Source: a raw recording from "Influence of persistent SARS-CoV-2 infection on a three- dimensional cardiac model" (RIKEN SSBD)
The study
The authors make cardiac microtissues, 3D sheets of cardiomyocytes, vascular endothelial cells and mural cells differentiated from human iPS cells (line 201B6) and kept in rocking culture. Persistently infected and uninfected (mock) tissues were filmed before and after a model of ischaemia-reperfusion.

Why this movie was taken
It is the infected, after-treatment recording, one per condition, made to assess beat rate and contractile motion. The living tissue was filmed after 18 h of hypoxia (<0.1% oxygen) and 48 h in normal oxygen; days since infection are not recorded. No pacing or stimulus during filming is recorded. Left: the image in grey at fixed contrast, apparently transmitted light, no fluorescent label. Right: a computed map of absolute fractional brightness difference from a running 6 s median (lightly smoothed; black 0, white 15% or more). It marks displaced texture, not calcium, voltage or force, and depends on local contrast; sustained shifts can fade from it. 399 frames, 0.15 s apart, 0 to 59.70 s, resampled from about 25 per second and shrunk 3-fold, so brief or fine motion may be missed. Scale unknown. Whether the before movie shows the same tissue or field is not recorded.

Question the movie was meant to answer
Does this infected tissue move after hypoxia and reoxygenation, and if so where, how often and how regularly?

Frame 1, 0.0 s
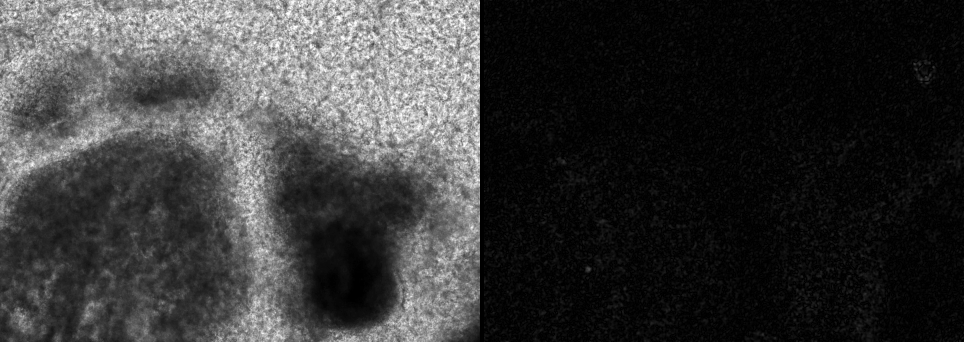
This is a human cardiac microtissue in which cardiomyocytes supply the contraction, while endothelial and mural cells supply vascular-type partners and matrix support. In healthy iPS-derived heart tissue, some cardiomyocytes depolarise spontaneously and gap junctions pass the action potential on. Calcium entry then triggers release from the sarcoplasmic reticulum, and the sarcomeres shorten together, so the sheet twitches without pacing. The experiment asks how much of that chain still works in persistently infected tissue after 18 h without oxygen and 48 h of recovery. Hypoxia drains ATP, and reoxygenation can add oxidative damage and calcium overload; infection could add lost myocytes or weakened coupling.

The tissue survives as material of uneven thickness: a broad, rounded mass, two smaller patches along its border and a lobed piece ending in a very dense knot, all absorbing or scattering the transmitted light. The paler gaps may be thin tissue or real separations, which matters because separated pieces could beat independently. The knot could be folded, compacted or dying tissue; density alone cannot tell.

At this instant the tissue lies close to its median position, with only faint, scattered difference signal barely above background. That fits rest between beats as well as arrest, so later frames must decide.

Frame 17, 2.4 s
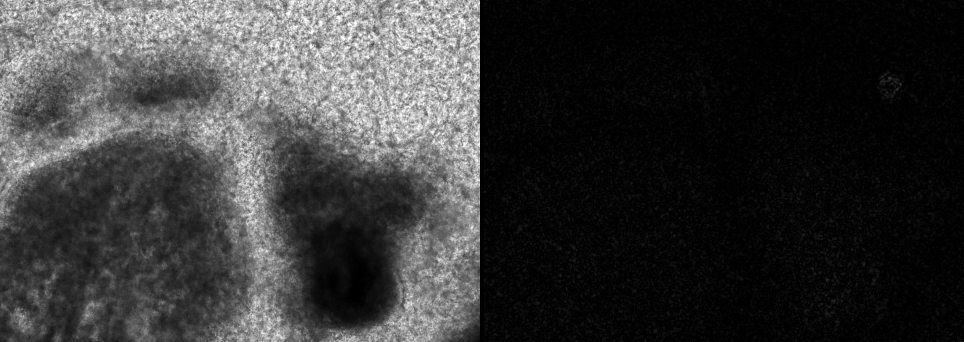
The tissue shows no visible twitch in these 2.4 s: the outlines of the broad mass, border patches and knotted lobe all hold still, and no pulse of difference signal rises and falls within any of them. Spontaneous beating in iPS-derived heart tissue is often somewhere around 0.5 to 1 beat per second, so a pause this long leans toward slow, intermittent or arrested beating, though it is too short to choose among them. Contraction too fine for this sampling also remains possible.

The faint speckle over the tissue fades gradually, which fits slow settling or drift, not the quick shortening and relaxation of sarcomeres. The clearest moving thing is a small ring-shaped signal beyond the lobe, gliding steadily in one direction. It is probably an out-of-focus loose cell or debris carried by the medium. Its travel is smooth, without recoil, so it gives no evidence of a beating tissue tugging on it.

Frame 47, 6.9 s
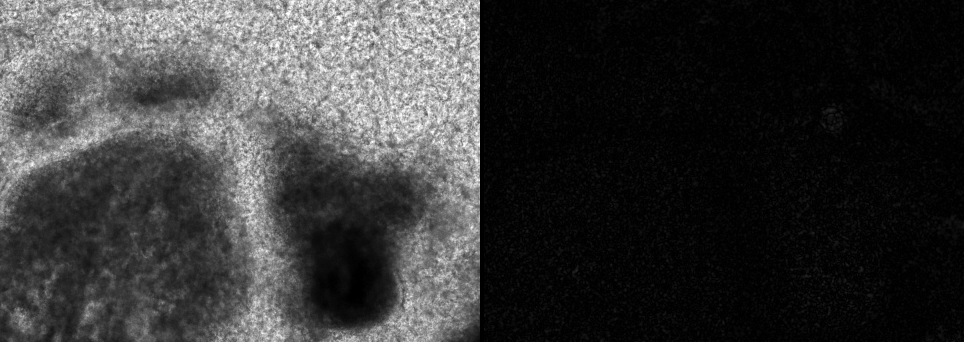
The tissue beats: after the opening rest, one strong, brief pulse of motion begins at 2.7 s, peaks near 2.9 s and is almost gone by 3.2 s. Shortening and most relaxation therefore fit within about half a second, the pace of a cardiomyocyte twitch. At the peak the outermost border patch shifts toward the lobe and the lobe's outer edge shifts inward, so the margins draw together and then return. The grainy medium farther out hardly moves, which argues against movement of the whole preparation. Some cardiomyocytes have probably kept or regained pacemaking, calcium release and shortening, although one pulse cannot yet separate a spontaneous beat from a chance disturbance.

Movement does not start everywhere together. At 2.7 s the thin tissue along and beyond the knot is already displaced while the patches are still; they move 0.15 s later. That could reflect conduction or one region pulling the next. The tissue then rests to 6.9 s, so any rhythm is slower than about one beat in 4 s.

The small ring glides on toward the lobe and a larger, fainter arc drifts in behind it, probably defocused particles carried by the medium.

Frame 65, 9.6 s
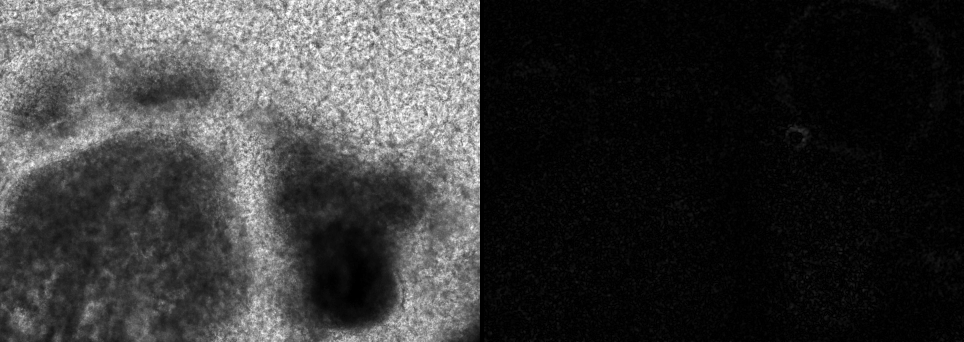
The tissue beats a second time: motion starts at about 7.05 s, peaks near 7.2 to 7.3 s and is essentially gone by 7.7 s. It matches the pulse near 2.9 s in strength, shape and duration, with the difference signal again running along the border patches and the lobe's outer edge and into the pale gap. Such a close repeat is hard to explain by a passing fluid disturbance, so this is very probably a spontaneous twitch. The spacing is about 4.4 s, or roughly 14 per minute, though one interval says nothing about regularity.

The order also repeats. At 7.05 s the thin tissue beside and beyond the knot is already moving while the patches are still, and they follow 0.15 s later. The broad mass and the knot's core respond weakly, and the knot at least may be too dense to show motion.

At 7.8 s, with the patches and lobe back at rest, a small region far from them in the medium, at the edge of view, shifts briefly. The same thing followed the first beat at a similar delay, so something beyond the field probably moves late in each cycle. The tissue then stays quiet to 9.6 s while the particles drift on.

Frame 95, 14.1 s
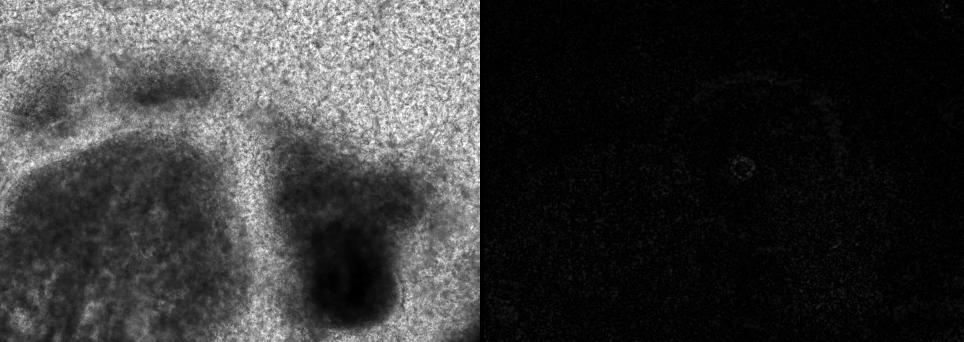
The tissue beats a third time: motion begins at 11.7 s, peaks near 11.9 s and has gone by about 12.5 s, retracing the arc of the 2.9 and 7.3 s beats along the border patches and the lobe's upper edge. Three matching pulses make a chance fluid disturbance very unlikely, and the drifting particles glide on smoothly. The spacing is about 4.6 s after 4.4 s, or roughly 13 per minute, though two intervals cannot establish regularity.

So some cardiomyocytes probably kept or regained pacemaking, calcium release and shortening. Movement again starts beside and beyond the knot at 11.7 s, with the outermost patch barely displaced, and reaches the patch 0.15 s later. A repeated order of this kind suggests an impulse or a pull travelling from the knot side, but motion alone cannot tell which, because one contracting region could drag the others. The broad mass again responds weakly; it may be non-contractile or stiff. The signal just beyond the margin may be thin tissue or displaced medium.

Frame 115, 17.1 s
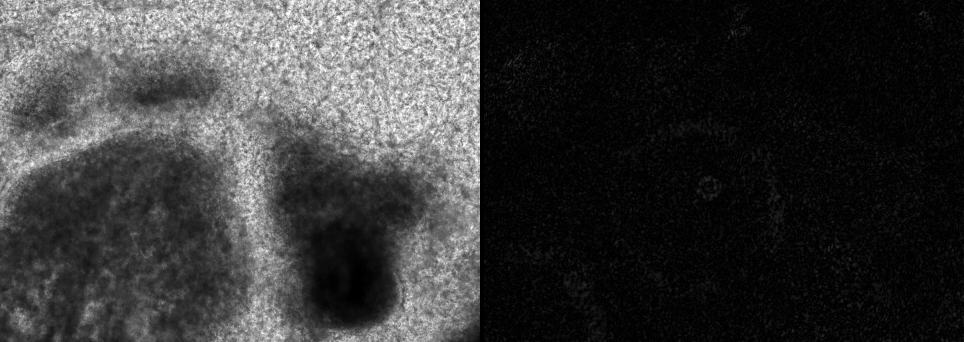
The tissue beats again: a fourth pulse is under way at 16.65 s, peaks near 16.8 s and is almost gone by 17.1 s, so shortening and most relaxation fit within about half a second. It follows the 11.9 s beat by 4.9 s. After intervals of 4.4 and 4.6 s, this gives slow beating near 13 per minute with a slight, steady lengthening. Such a rhythm suggests that a surviving pacemaking site fires slowly, though blocked impulses or twitches too weak to see could give the same spacing.

Motion again follows the outer border of the patches and lobe, and reaches the pale gap beside the broad mass. When the beat first shows, the tissue beside the knot is already fully displaced and the outermost patch only about halfway, so the knot side leads once more. The grainy medium farther out stays nearly still, which argues against movement of the whole preparation. The strongest signal lies just outside the dense tissue, probably in a thin fringe that moves with it, so it need not mark the contracting myocytes.

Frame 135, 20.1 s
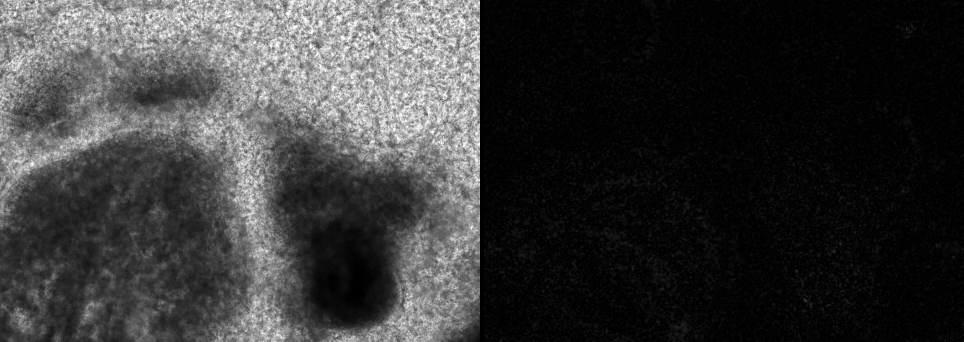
The tissue is resting between beats: the last traces of the 16.8 s pulse are gone from the patches and lobe by about 17.6 s, and no new pulse crosses the patches, lobe or broad mass by 20.1 s. This pause fits the spacing of 4.4 to 4.9 s, which puts the next beat between about 21 and 22 s, so it neither tests nor weakens the slow rhythm. During such a rest, cardiomyocytes normally pump calcium back into the reticulum or out of the cell while pacemaking cells depolarise slowly toward threshold; here that is inferred. The map cannot show resting tension either.

The faint curved signal over the broad mass is not contraction. It closes inward gradually over 3 s without recoil, far slower than a twitch, and its arc crosses the pale gap and dense tissue without following their borders. It is probably the large defocused particle nearing focus, while the small ring drifts over the broad mass and fades.

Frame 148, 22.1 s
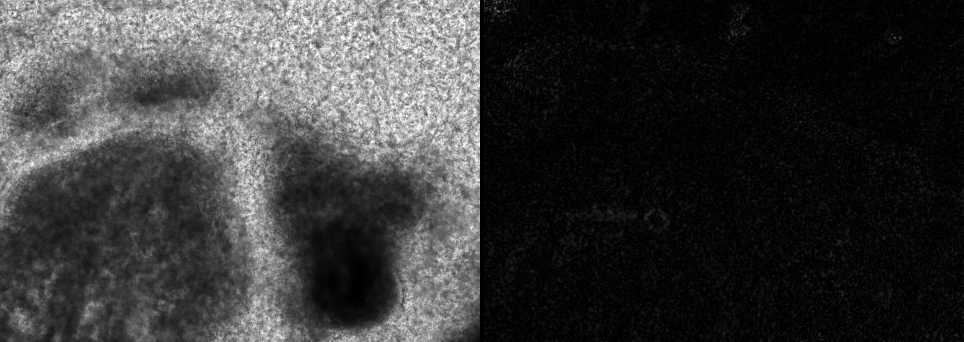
The tissue fires a fifth beat: movement begins at 21.6 s, peaks near 21.8 s and is almost back at rest by 22.1 s, so most visible shortening and relaxation fit within about 0.5 s. Each contraction therefore remains brisk, with no sign here of the slow relaxation that poor calcium removal could cause, although motion is only a rough guide to that.

The gap since 16.8 s is 5.0 s, after 4.4, 4.6 and 4.9 s. The interval has lengthened a little with every beat, so the rhythm may be slowing gradually, to about 12 per minute. The pacemaking cells may be reaching threshold later, perhaps from injury or simply cooling during filming; five beats cannot decide.

The beat again starts on the knot side: at 21.6 s the thin tissue beside and beyond the knot is displaced while the outermost patch is still. Motion then peaks at that patch and along the lobe's outer edge, while the broad mass and knot respond weakly. The order is now familiar, but conduction between coupled myocytes and passive dragging both remain open.

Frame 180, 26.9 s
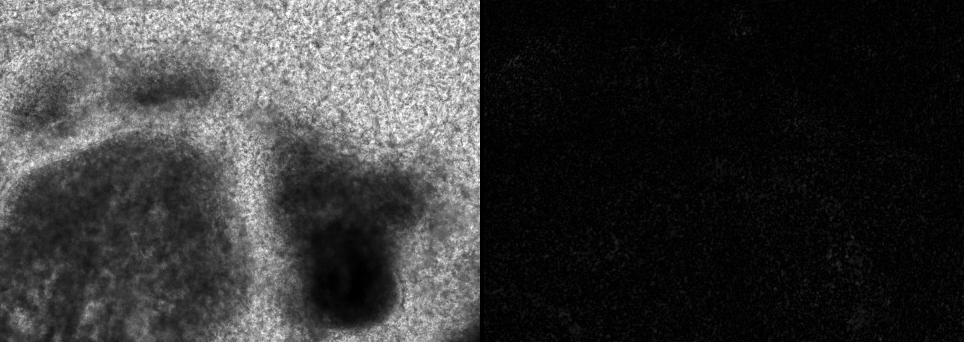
The tissue beats a sixth time, between 26.4 and 26.7 s with a peak near 26.5 s, after resting since 22.1 s. The interval is about 4.75 s, slightly shorter than the 5.0 s before it, so the gradual lengthening of the first five beats has stopped for now and the rate stays near 12 to 13 per minute. One shorter interval suggests a pacemaking site that wanders a little rather than one that is steadily failing.

The contraction is as strong and brisk as the earlier ones. When it first shows, the tissue beside and beyond the knot is already at full displacement and the outermost patch about halfway; the patch then peaks together with the lobe's outer edge. By 26.9 s only faint signal remains over the patches and at a spot near the edge of view that also shone as the fifth beat faded. That spot is probably loose tissue or fringe that returns last.

The faint arc creeping from the broad mass across the pale gap to the knot is probably another defocused particle. It takes about 4 s and never recoils, unlike a twitch or a spreading contraction.

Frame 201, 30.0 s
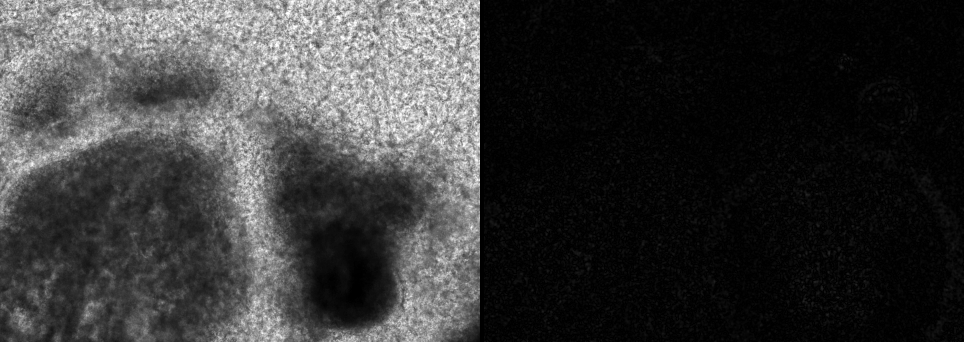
The tissue rests up to 30.0 s: the faint trace of the 26.5 s contraction over the border patches is gone by 27.3 s, and the patches, lobe and broad mass then hold their outlines. Only about 3.5 s have passed since that beat, so with recent intervals of 4.75 to 5.0 s the silence is expected, and the next beat is due near 31.5 s. No small extra twitch interrupts the pause, which favours one slow pacemaking rhythm over additional ectopic firing.

At about 27.2 s, with the patches and lobe already quiet, a small region at the far edge of view in the medium shifts briefly. It has done so about 0.6 s after each earlier beat, so it probably belongs to tissue or fluid beyond the field that moves late in the cycle, not to a new beat.

The broad arc moving outward past the knot is probably the large defocused particle, since it glides steadily for 3 s without recoil. A smaller ring enters beyond the lobe and drifts the opposite way, which suggests particles in different fluid layers, not tissue pulling on either.

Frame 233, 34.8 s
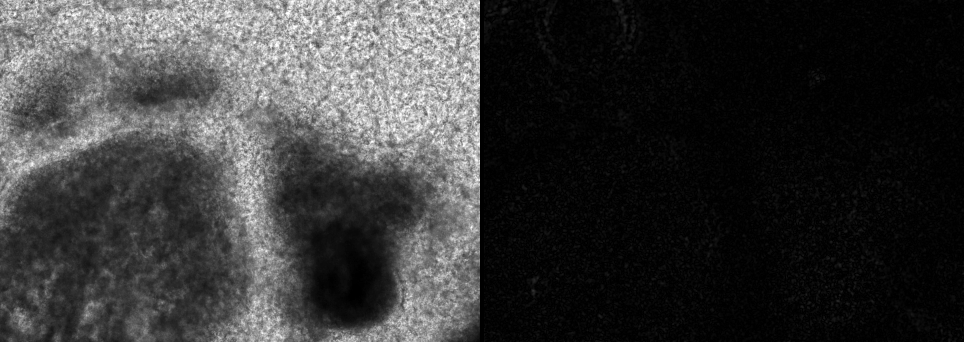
The tissue beats strongly again: the border patches and lobe are quiet at 30.8 s, move together near 31.6 s and are back at baseline by 32.4 s. This seventh beat comes 5.1 s after the sixth, close to the expected time. The last three intervals, 5.0, 4.75 and 5.1 s, scatter without a trend, so slow pacemaking continues near 12 per minute and the idea of progressive slowing loses support.

Movement again peaks along the outermost patch and the lobe's outer edge and enters the pale gap, while the broad mass responds weakly. At 31.5 s the tissue beside and beyond the knot has already reached full displacement and the outermost patch less than a third of its own, so the knot side still leads. This repeatable pattern suggests a stable sequence of contraction or pulling, without proving where the impulse starts. The tissue then rests to 34.8 s; the ring entering above the patches glides without recoil, probably another loose particle.

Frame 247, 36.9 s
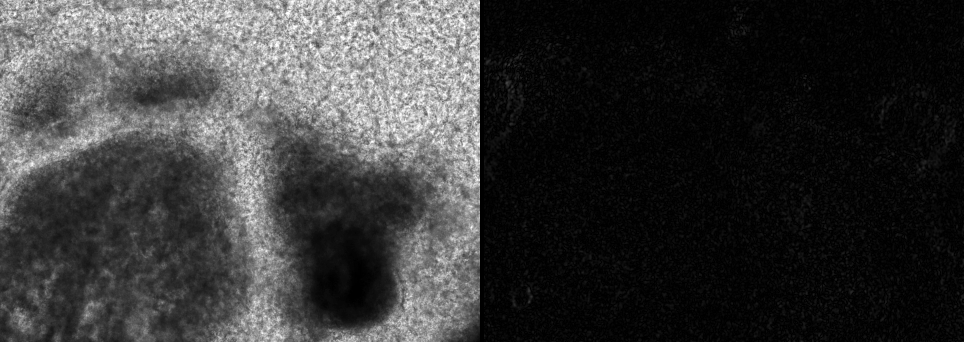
The tissue beats again, on schedule. The border patches and lobe are at rest at 36.2 s, move together at 36.6 s and are almost still by 36.9 s. The gap since the 31.6 s beat is about 5.0 s, so the cardiomyocytes keep a slow rhythm near 12 per minute. This further weakens the idea of progressive slowing: the interval lengthened over the first five beats and has since stayed near 5 s.

Visible motion fills at most about 0.7 s of each cycle, and no extra twitch appears between 34.8 and 36.2 s. The low rate therefore probably reflects infrequent impulses rather than sluggish shortening or relaxation, though force remains unmeasured. Infection, hypoxia and cooling cannot be separated as causes here.

Motion again runs along the outer border from outermost patch to lobe edge and into the pale gap, with weak response in the broad mass and knot. The order is readable: at 36.45 s the thin tissue beside and beyond the knot is displaced while the outermost patch is still, and the patch moves fully by 36.6 s. That fits an impulse arriving from the knot side, or a pull from there reaching the patch later.

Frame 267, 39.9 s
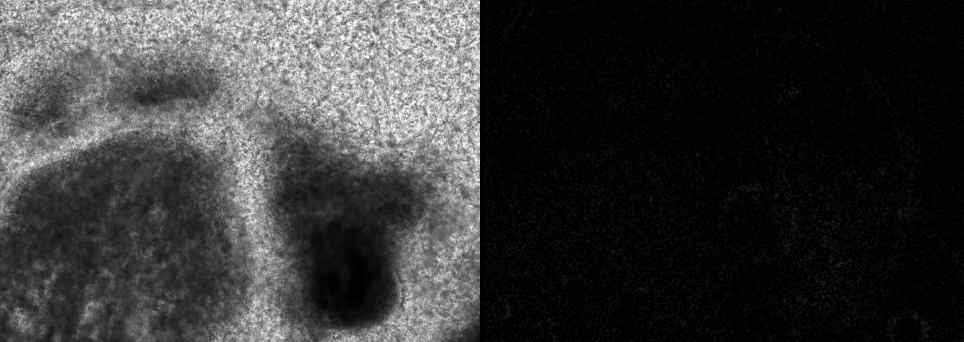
The tissue rests between beats from 36.9 to 39.9 s: the border patches, lobe, broad mass and knot hold their outlines, and no pulse runs along their outer margin. Only about 3.3 s have passed since the 36.6 s beat, so this silence is expected at a cycle near 4.9 s, with the next beat due around 41.5 s. These views are about 0.5 s apart, so an extra twitch as large as the others would probably have shown. That favours a single slow pacemaking rhythm over frequent ectopic firing, though weak or local twitches could still escape.

The faint trace beside the outermost patch at 36.9 s slides away by 37.4 s instead of fading in place, so it is probably a drifting particle rather than late relaxation. A defocused ring likewise glides from beyond the lobe across it toward the pale gap over about 3 s. It ignores tissue borders and shows no recoil, so it does not represent a conducted contraction.

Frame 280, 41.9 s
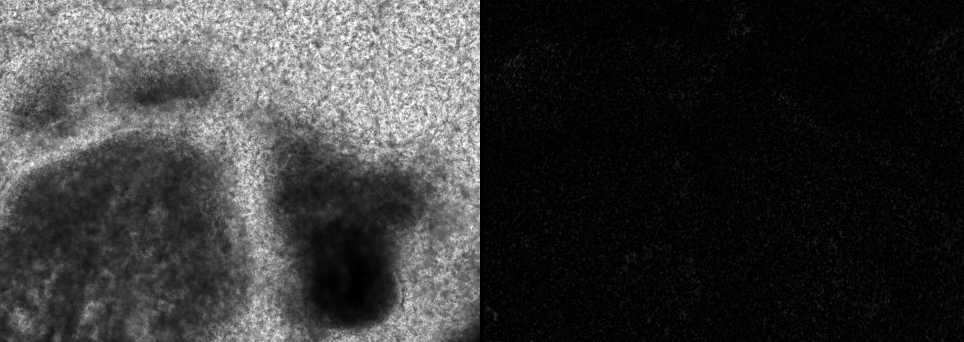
The tissue beats on the predicted schedule: the border patches and lobe are still essentially quiet at 41.3 s, move strongly at 41.5 s and are almost at rest by 41.9 s. The interval is again about 4.9 s, close to the 5.0 s before it, so the slow rhythm near 12 per minute now looks regular. The lengthening over the first five beats has not continued. A single dominant pacemaking site, reaching threshold slowly but reliably, is the simplest explanation, although regularly blocked impulses from a faster site could look the same.

Visible shortening and most relaxation again fit within about 0.6 s, with only a trace left at the outermost patch. Motion keeps its usual pattern, strongest at that patch and along the lobe's outer edge, weak in the broad mass and knot. At 41.3 s faint streaky signal appears beside and beyond the knot: it is the first movement of this beat, and earlier beats caught this early began the same way. The first shift there runs along the knot away from the patches and grows toward the edge of view, so contraction probably begins on that side, perhaps outside the field. Passive tugging could give the same order.

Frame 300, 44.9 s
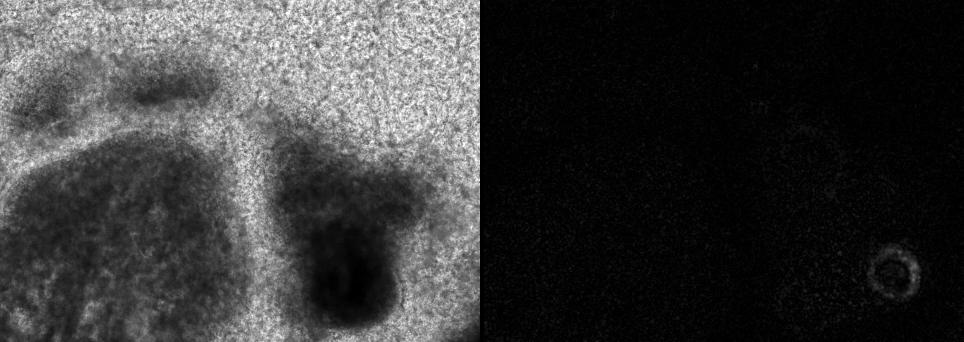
The tissue is resting between beats: the last trace of the 41.5 s contraction at the outermost patch is gone by 42.3 s, and the patches, lobe, broad mass and knot then stay still to 44.9 s. Only about 3.4 s have passed since that beat, so at a cycle near 4.9 s the next is due around 46.4 s. This silence is expected and does not test the rhythm. No extra twitch appears.

The sharp ring that enters beyond the knot at about 42.9 s is probably another loose cell or debris particle slightly out of focus. It approaches the knot at a nearly steady pace, keeping its size, without the jerk and recoil of attached, contracting tissue. A fainter, larger ring drifts over the lobe in the same way. Such particles do not explain the early streaks beyond the knot at 41.3 s, because those spread over a wide stretch of tissue on both sides of the knot and recur at the start of earlier beats.

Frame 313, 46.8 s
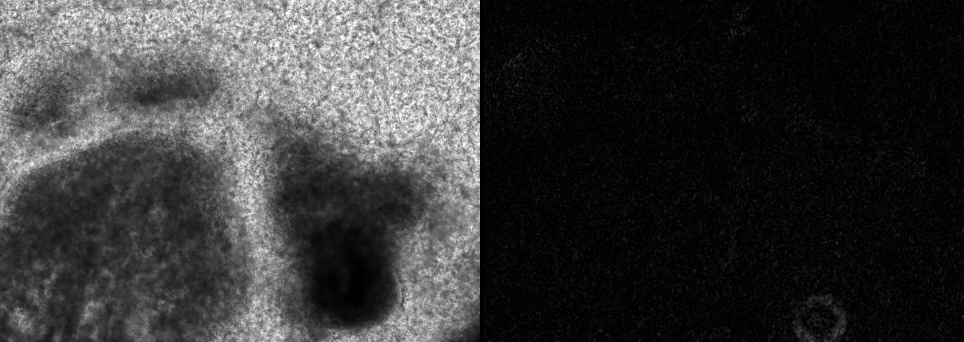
The tissue beats again at the predicted time: the border patches and lobe are still at rest at 46.2 s, move strongly at 46.5 s and are nearly still by 46.8 s. This interval, about 5.0 s after 4.9 s, strengthens the case for one slow, reliable pacemaking rhythm near 12 per minute, though regular block of a faster site is still possible.

Motion keeps its usual pattern, strongest at the outermost patch and along the lobe's outer edge, with signal in the pale gap and little in the broad mass. The last trace again lingers at the outermost patch. That part is displaced farthest, so it probably has farther to return rather than relaxing more slowly; it loses about half its signal in step with the lobe's edge.

The knot side leads here too. Nothing moves at 46.2 s, but at 46.35 s the tissue beside and beyond the knot is already at full displacement while the outermost patch has covered little more than a third of its travel. The ring glides past the knot throughout the beat without an obvious jerk, which argues against whole-stage movement.

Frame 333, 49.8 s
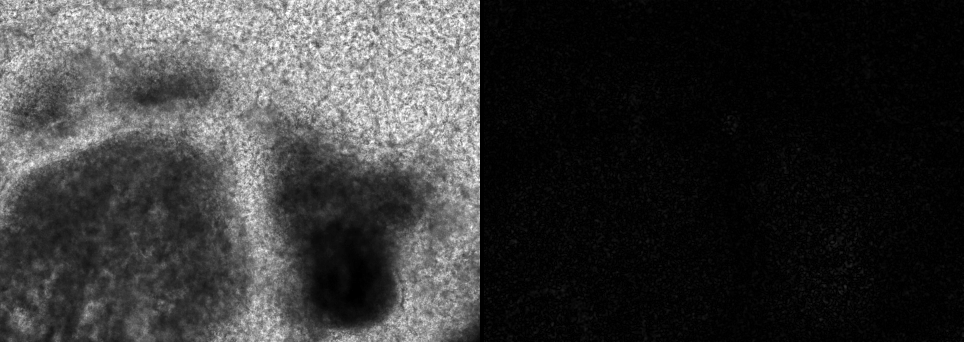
The tissue is resting between beats: the last trace of the 46.5 s contraction at the outermost patch is gone by 47.3 s, and the patches, lobe and broad mass then hold their outlines to 49.8 s. Visible relaxation is therefore complete within about 0.8 s, leaving the myocytes still for most of each cycle. Only 3.3 s have passed since that beat, so the silence is expected at a cycle near 4.9 s, with the next beat due around 51.4 s. No extra twitch appears, although views about 0.5 s apart could miss a weak or brief one.

The faint grain over the knot does not suggest weak, disorganised contraction. It neither pulses nor shifts the knot's edge, and is probably image noise, which a fractional map enlarges where little light gets through. The ring glides past the knot and out of view without recoil, as a loose particle would.

